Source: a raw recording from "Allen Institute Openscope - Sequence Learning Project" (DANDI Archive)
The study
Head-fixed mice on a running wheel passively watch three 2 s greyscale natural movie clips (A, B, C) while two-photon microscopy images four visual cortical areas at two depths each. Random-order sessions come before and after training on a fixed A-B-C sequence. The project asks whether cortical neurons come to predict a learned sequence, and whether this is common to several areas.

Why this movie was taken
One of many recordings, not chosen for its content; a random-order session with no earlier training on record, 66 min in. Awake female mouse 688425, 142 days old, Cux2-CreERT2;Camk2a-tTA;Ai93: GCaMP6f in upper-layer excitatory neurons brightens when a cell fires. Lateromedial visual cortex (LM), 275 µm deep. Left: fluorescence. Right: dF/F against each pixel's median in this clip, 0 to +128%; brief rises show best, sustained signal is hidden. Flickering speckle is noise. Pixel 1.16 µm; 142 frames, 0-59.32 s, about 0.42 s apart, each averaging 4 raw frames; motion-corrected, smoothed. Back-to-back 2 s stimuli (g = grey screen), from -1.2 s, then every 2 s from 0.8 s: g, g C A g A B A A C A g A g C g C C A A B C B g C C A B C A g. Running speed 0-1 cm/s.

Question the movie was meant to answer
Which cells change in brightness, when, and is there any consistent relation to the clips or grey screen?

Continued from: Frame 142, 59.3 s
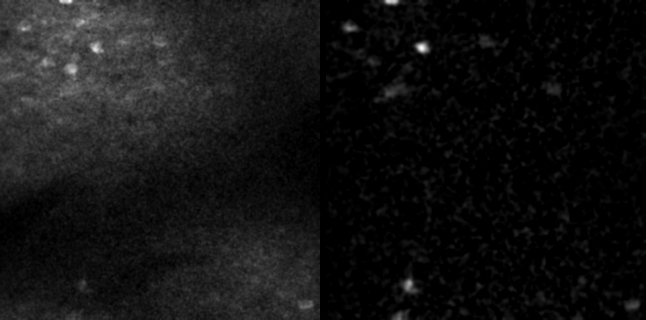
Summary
Upper-layer pyramidal neurons in LM fire in sparse bursts. Calcium entering with each burst brightens GCaMP6f, and the signal usually halves in 0.4-1.1 s as calcium is cleared. Over 59 s the population passed activity among small, changing sets of cells, during grey and clips alike, with no field-wide response to any stimulus. It nearly fell silent at times, such as late in A (6.7 s) and early in C (55.1 s), and several cells became active together at others, as in grey at 8.4 and 22.3 s.

One neuron stood out. Active in grey at 0 s, it burst again soon after grey began at 21.5, 25.7, 29.4 and 45.4 s, and was rising at 59.3 s. The three middle bursts lit its dendrites, and its soma decayed slowly, staying raised for about 10 s after the burst at 30.3 s. The tissue barely moved sideways, and neighbouring structures held steady as this cell rose. Many other bursts straddled stimulus changes, which suggests a large share of ongoing activity alongside visual drive.

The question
Yes, in part. Presentations of the same stimulus recruited more similar cells at more similar times than different stimuli did, beyond any of 2,000 shuffles of the stimulus order. Individual cells are sparse and unreliable, however.

- Grey: the brightest neuron rose 0.2-0.9 s after grey replaced a clip in five of six cases (not after 6.8 s), and showed no comparable rise during any clip. It may signal the clip's end or the uniform screen.
- B: a shadow-border soma fired about 1 s into three of four B clips (40.0, 43.8, 53.9 s) and in no other stimulus. An edge cell fired 1.0-1.4 s into all four, but also around C's onset at 2.9 s.
- C: a mid-field soma fired in four or five of nine C clips, mostly 1.0-1.4 s in. A near-edge cell fired in five, one weakly, but also in grey at 25.2 s. A far-corner cell fired 0.4-0.9 s into three. None answered every C.
- A: the cell beside the brightest neuron fired strongly only in A, 1.3-1.7 s in at 20.2, 38.3 and 58.5 s, and earlier at 23.1 s, but missed most A clips.

These cells were picked out after the fact, B played only four times, and eye movements are not shown, so single-cell tuning needs the full session.

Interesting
1. The brightest neuron has an evenly filled soma and unusually slow decay. Its signal halved in about 3 s after 45.4 s, while other cells took 0.4-1.1 s. GCaMP overload with nuclear filling, a recognised sign of GCaMP side-effects [PMC9699699], could explain this, as could continued firing. I am moderately confident the cell is abnormal, less so why. A nuclear marker with paired electrical recording would test it.

2. Its dendrites lit widely during the larger bursts (22.3, 26.1, 30.3 s) and dimmed before the soma. This probably reflects back-propagating spikes and faster clearance from thin processes. I am fairly confident of dendritic calcium, less of its origin. Faster volumetric imaging with somatic recording could separate back-propagation from local dendritic spikes.

3. Two separate cells fired together about 1 s into B (40.0, 43.8, 53.9 s). A shared response to one scene is the simplest reading, and I am fairly confident the pairing is not chance. Aligning the full session to movie frames, with pupil records and shuffled controls, would show which scene drives them and how often they fail.

